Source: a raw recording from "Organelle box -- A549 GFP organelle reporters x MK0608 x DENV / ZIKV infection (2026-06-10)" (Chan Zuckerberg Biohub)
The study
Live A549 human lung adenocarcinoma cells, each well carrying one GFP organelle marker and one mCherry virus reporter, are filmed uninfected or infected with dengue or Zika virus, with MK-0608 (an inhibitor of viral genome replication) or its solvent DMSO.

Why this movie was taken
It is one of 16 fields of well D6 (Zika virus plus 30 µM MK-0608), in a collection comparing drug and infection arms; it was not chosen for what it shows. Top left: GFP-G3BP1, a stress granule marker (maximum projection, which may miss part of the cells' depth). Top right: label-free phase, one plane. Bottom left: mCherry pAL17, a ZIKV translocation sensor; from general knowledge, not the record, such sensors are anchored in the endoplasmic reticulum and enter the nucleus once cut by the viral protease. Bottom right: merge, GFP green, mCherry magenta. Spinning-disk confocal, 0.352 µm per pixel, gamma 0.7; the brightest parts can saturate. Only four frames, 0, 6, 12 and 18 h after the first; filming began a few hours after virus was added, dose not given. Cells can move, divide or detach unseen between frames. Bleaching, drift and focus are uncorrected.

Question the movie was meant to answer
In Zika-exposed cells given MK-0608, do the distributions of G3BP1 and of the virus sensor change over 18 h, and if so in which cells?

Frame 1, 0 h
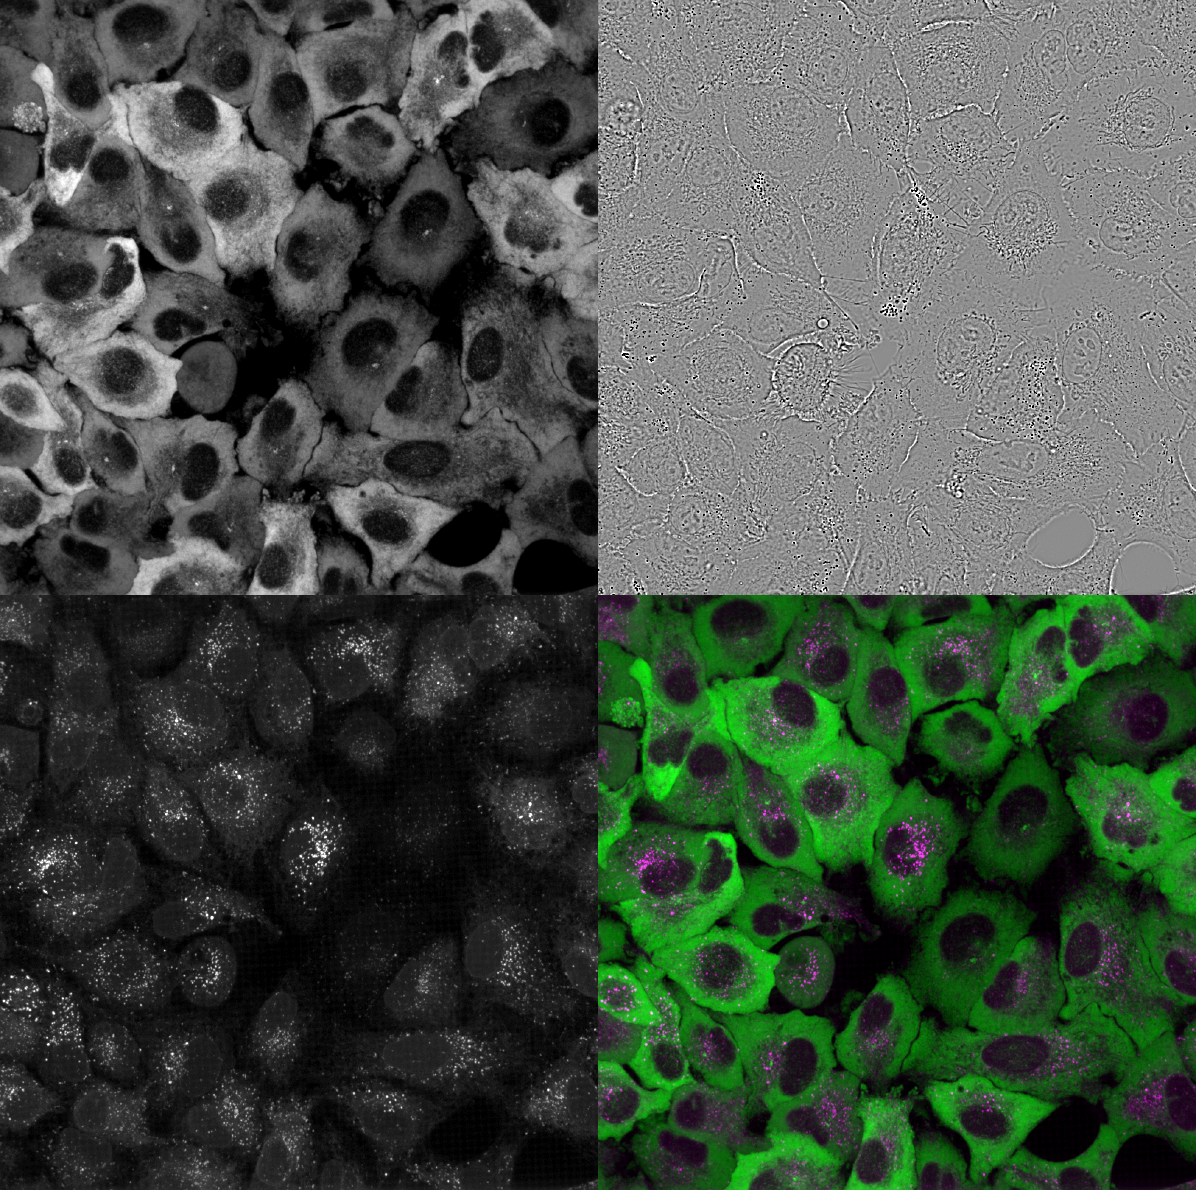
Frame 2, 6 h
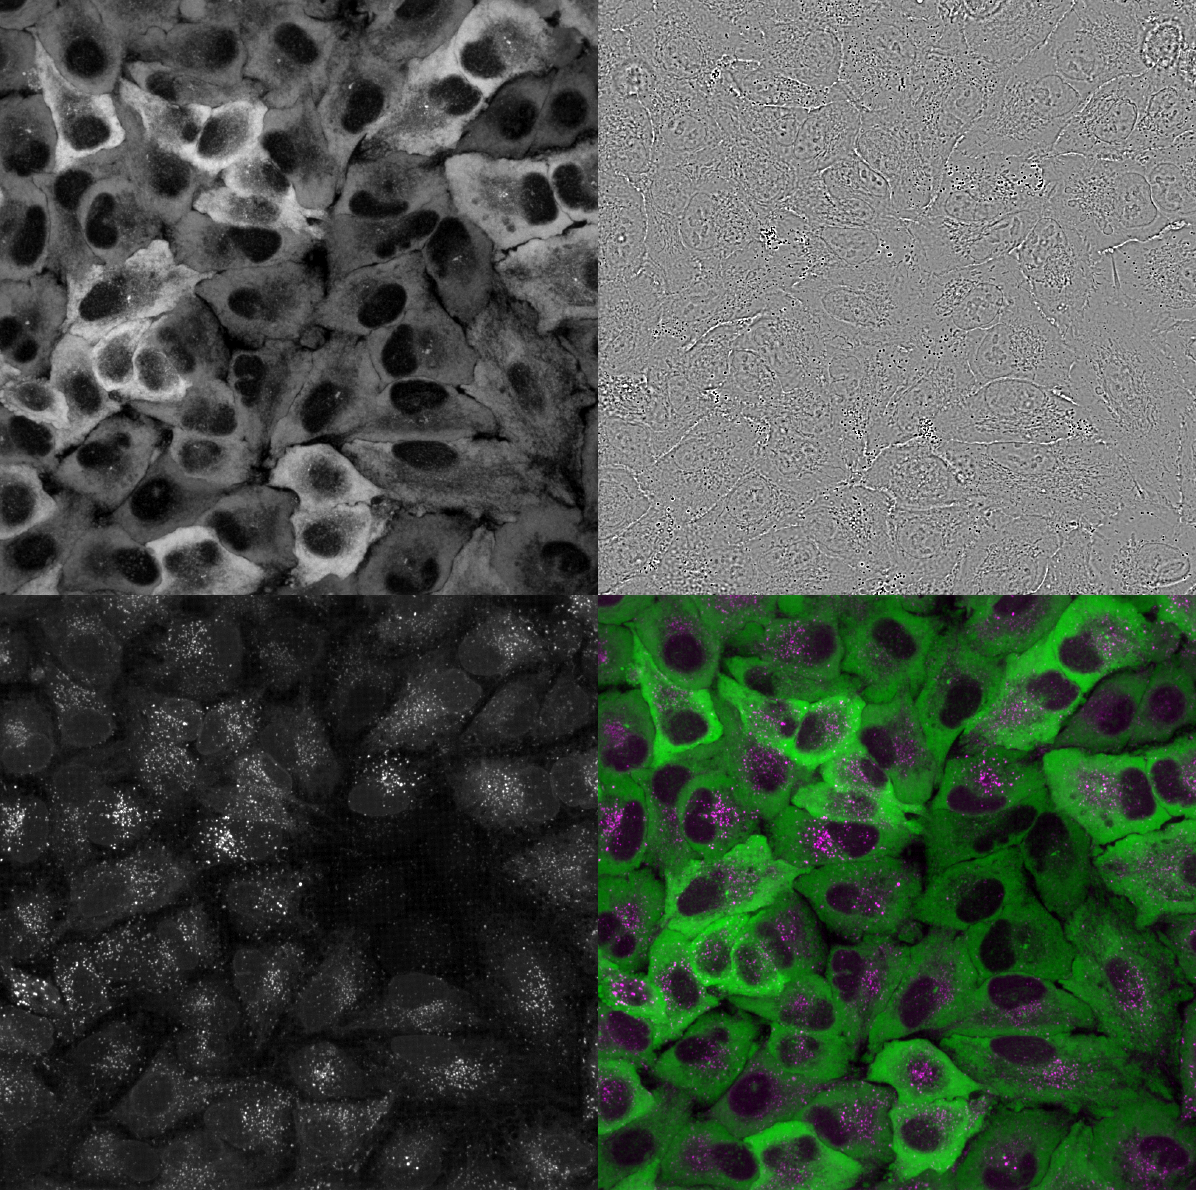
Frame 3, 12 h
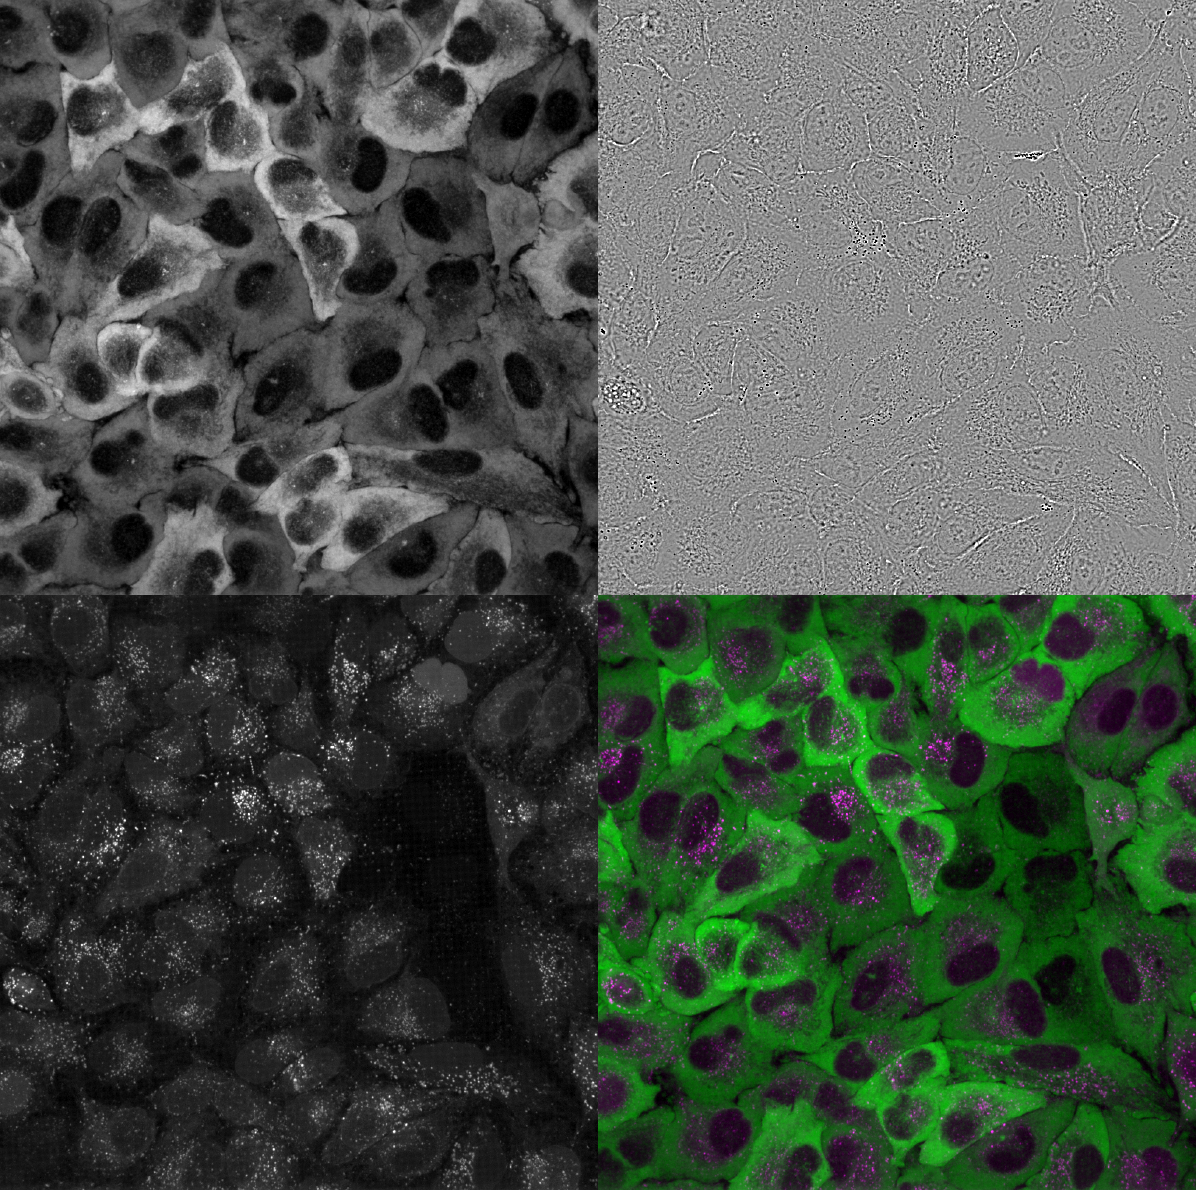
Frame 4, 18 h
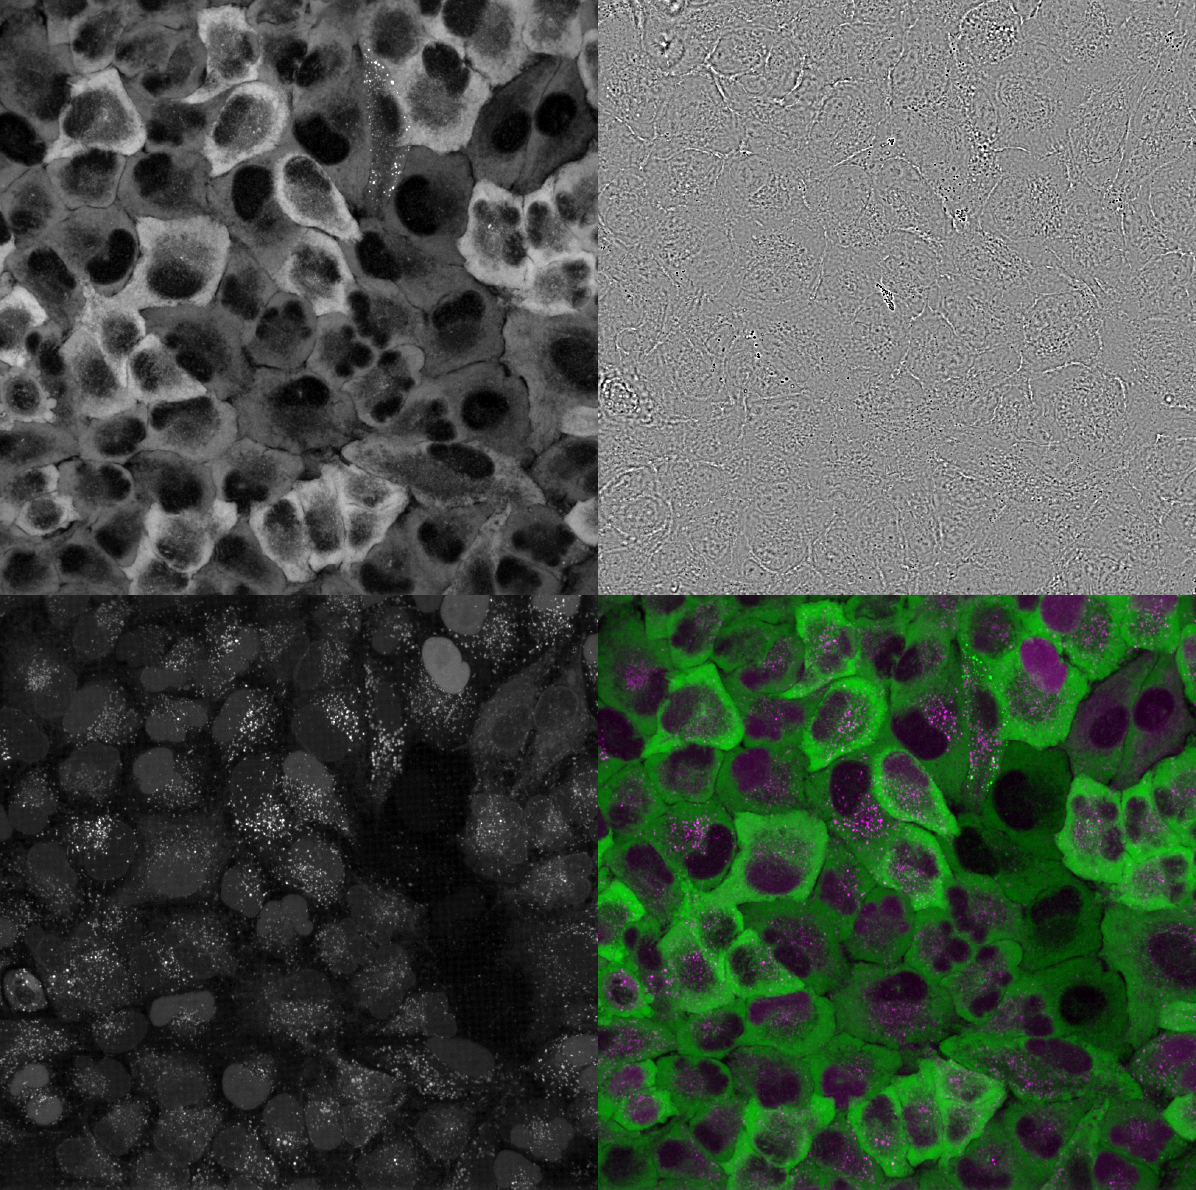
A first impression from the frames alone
A single cell has dozens of G3BP1 foci and a depleted cytoplasm, with sensor that looks uncut. At 18 h this cell has gathered its G3BP1 into many bright foci against dim cytoplasm, while its neighbours stay smooth. The number of foci and the loss of diffuse signal fit true stress granules rather than the one to few foci seen elsewhere. Its nucleus is not filled with sensor, so G3BP1 condensation may come before detectable protease, or occur where RNA sensing (for example PKR) stalls translation and so prevents viral protein synthesis. Its position beside the strongest sensor cell could reflect a signal or virus passing between neighbours, but this is one example. Non-viral stress or early death is also possible.

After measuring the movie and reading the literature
One cell with G3BP1 dots, cause unproven
In a Zika-exposed, drug-treated well one narrow cell shows dozens of G3BP1 dots at 18 h while the virus sensor has not filled its nucleus, but one cell in a last frame cannot show whether virus caused the dots, whether they come before the viral protease, or whether a neighbour triggered them.

What cannot be tested comes first. Nothing here reports infection, double-stranded RNA, stress-granule identity, PKR or death in this cell, and no frame follows 18 h. The order of foci and protease, and any influence of the neighbour, are therefore open.

What is seen is one cell. At 18 h a narrow cell in the upper right has dozens of small G3BP1 foci along its edges while the cells around it look smooth. At a moderate threshold it has 6.0 peaks per 1000 px against 0.25 to 2.3 in three neighbours; at a low threshold it does not stand out. The foci do not follow the mCherry puncta beyond chance. The GFP panel is a maximum projection, so foci of an overlapping cell could be misassigned, though it would hardly create them.

Its nucleus is not filled with sensor: 13.7, within the range of uninfected fields, against 63 next door. It is nevertheless a little above its own diffuse cytoplasm, so 'uncut' is too strong. Nor is the cytoplasm shown to be depleted: the probable same cell was nearly as dim at 12 h, before foci.

Other movies place it. Foci-rich cells occur in 4 of 4 infected movies and in neither of two uninfected ones. The measured rise over time holds in D6_4 and C6_3 only; in this field and in D6_9 the number of strict groups is not above uninfected DMSO at 18 h. Of 13 foci-rich cells picked by eye at 18 h in D6_4 and D6_9, 12 have nuclear sensor at 30 or above. That is against foci first as the usual order, although filled nuclei without foci also exist, including the brightest here. Two C6_3 cells had rising nuclear sensor when foci were first seen, one only to 13.1, so the order is not resolved at six-hour spacing.

The single clear match, in D6_9 at 6 h, lies by a blebbing cell with foci; at 12 h a smooth cell sits in its place, so those foci may have dissolved. This fits general stress about as well as virus. I put a viral response at 45%, other stress at 43%, a neighbour's signal at 9% and artefact at 3%.

The nearest opened paper reports granules in a minority of fixed Zika-infected Huh7 cells. Wild-type A549 can instead make small RNase L-dependent G3BP1 bodies without PKR, so many foci do not establish stress granules. What remains new is one unexplained live cell pairing foci with an unfilled sensor nucleus.

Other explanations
(a) Non-viral or general stress, with or without death, about 43%. For: the cell is narrow, squeezed, granular in phase and has large mCherry puncta; the one other clear unfilled foci-rich cell (D6_9, 6 h, nuclear 10.9) is beside a blebbing cell that also has foci. Against: 0 such cells in eight uninfected frames, though a rare event could be missed. Against death for the D6_9 cell: at 12 h a smooth cell with similar place and phase granules sits there, so its foci may have dissolved; identity is not established. The fate of our cell is unknown.
(b) Signal or virus passing from the bright neighbour, about 9%. For: 1 of 1 cell touches the field's brightest nucleus. Against: each cell in a confluent sheet has several neighbours, other neighbours of that bright cell are smooth, and in D6_4 and D6_9 at 18 h foci are mostly in sensor-positive cells themselves. A randomised distance test was not run: one cell gives none.
(c) Artefact (bleed-through, focus, or foci from an overlapping cell in the projection), about 3%. Bleed-through is measured and rejected; overlap is not tested.
(d) Stress granule or RNase L-dependent body: undecided within any biological reading. Number of foci does not identify true stress granules.

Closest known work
Nearest opened: PMC6613768 (passages). Fixed Huh7 cells with Zika; granules by several markers in 1 to 25% of untreated infected cells, about 10% for TIA-1 with two strains. Same: a minority of Zika-infected cells with granules. Differs: fixed, another cell line, no protease sensor, no drug. What is left as new: only the pairing, in one live cell, of G3BP1 foci with an unfilled sensor nucleus under MK-0608.
PMC10830107 (passages): wild-type A549 are said to make RNase L bodies rather than stress granules in response to dsRNA; Zika with G3BP1 staining in RNase L-knockout A549. No sensor timing.
PMC7008361 (passages): small, spherical G3BP1 foci in A549 after poly(I:C), independent of PKR and eIF2alpha phosphorylation. This weakens the step from many foci to true stress granules to PKR.
PMC8976915 (not opened, abstract opening): G3BP1 granules in uninfected bystander cells, feline calicivirus.
PMC10653888 (not opened, abstract opening): PKR-dependent eIF2alpha phosphorylation in dengue and Zika.

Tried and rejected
A difference-of-Gaussians count was swamped by texture, and a contrast count still gave many clusters in uninfected cells. The strict count separates C6_3 at 12 and 18 h and D6_4 at 18 h from uninfected fields, but not D6_10 or D6_9 by number of groups; there only group size differs (16 and 29, against 11). Its thresholds were chosen after seeing the movies. Nuclear percentiles use dark GFP minima (about 100 per frame, some not nuclei), so ranks are approximate. Cells were picked by eye, not blind, with no matched count of foci-free filled cells. Not run: whole-nucleus segmentation, spatial randomisation, overlap in depth (raw stacks not available), and the four unopened movies; the call limit is spent. My first draft said foci increase late across infected fields and implied death of the D6_9 cell; both were too broad and are narrowed.

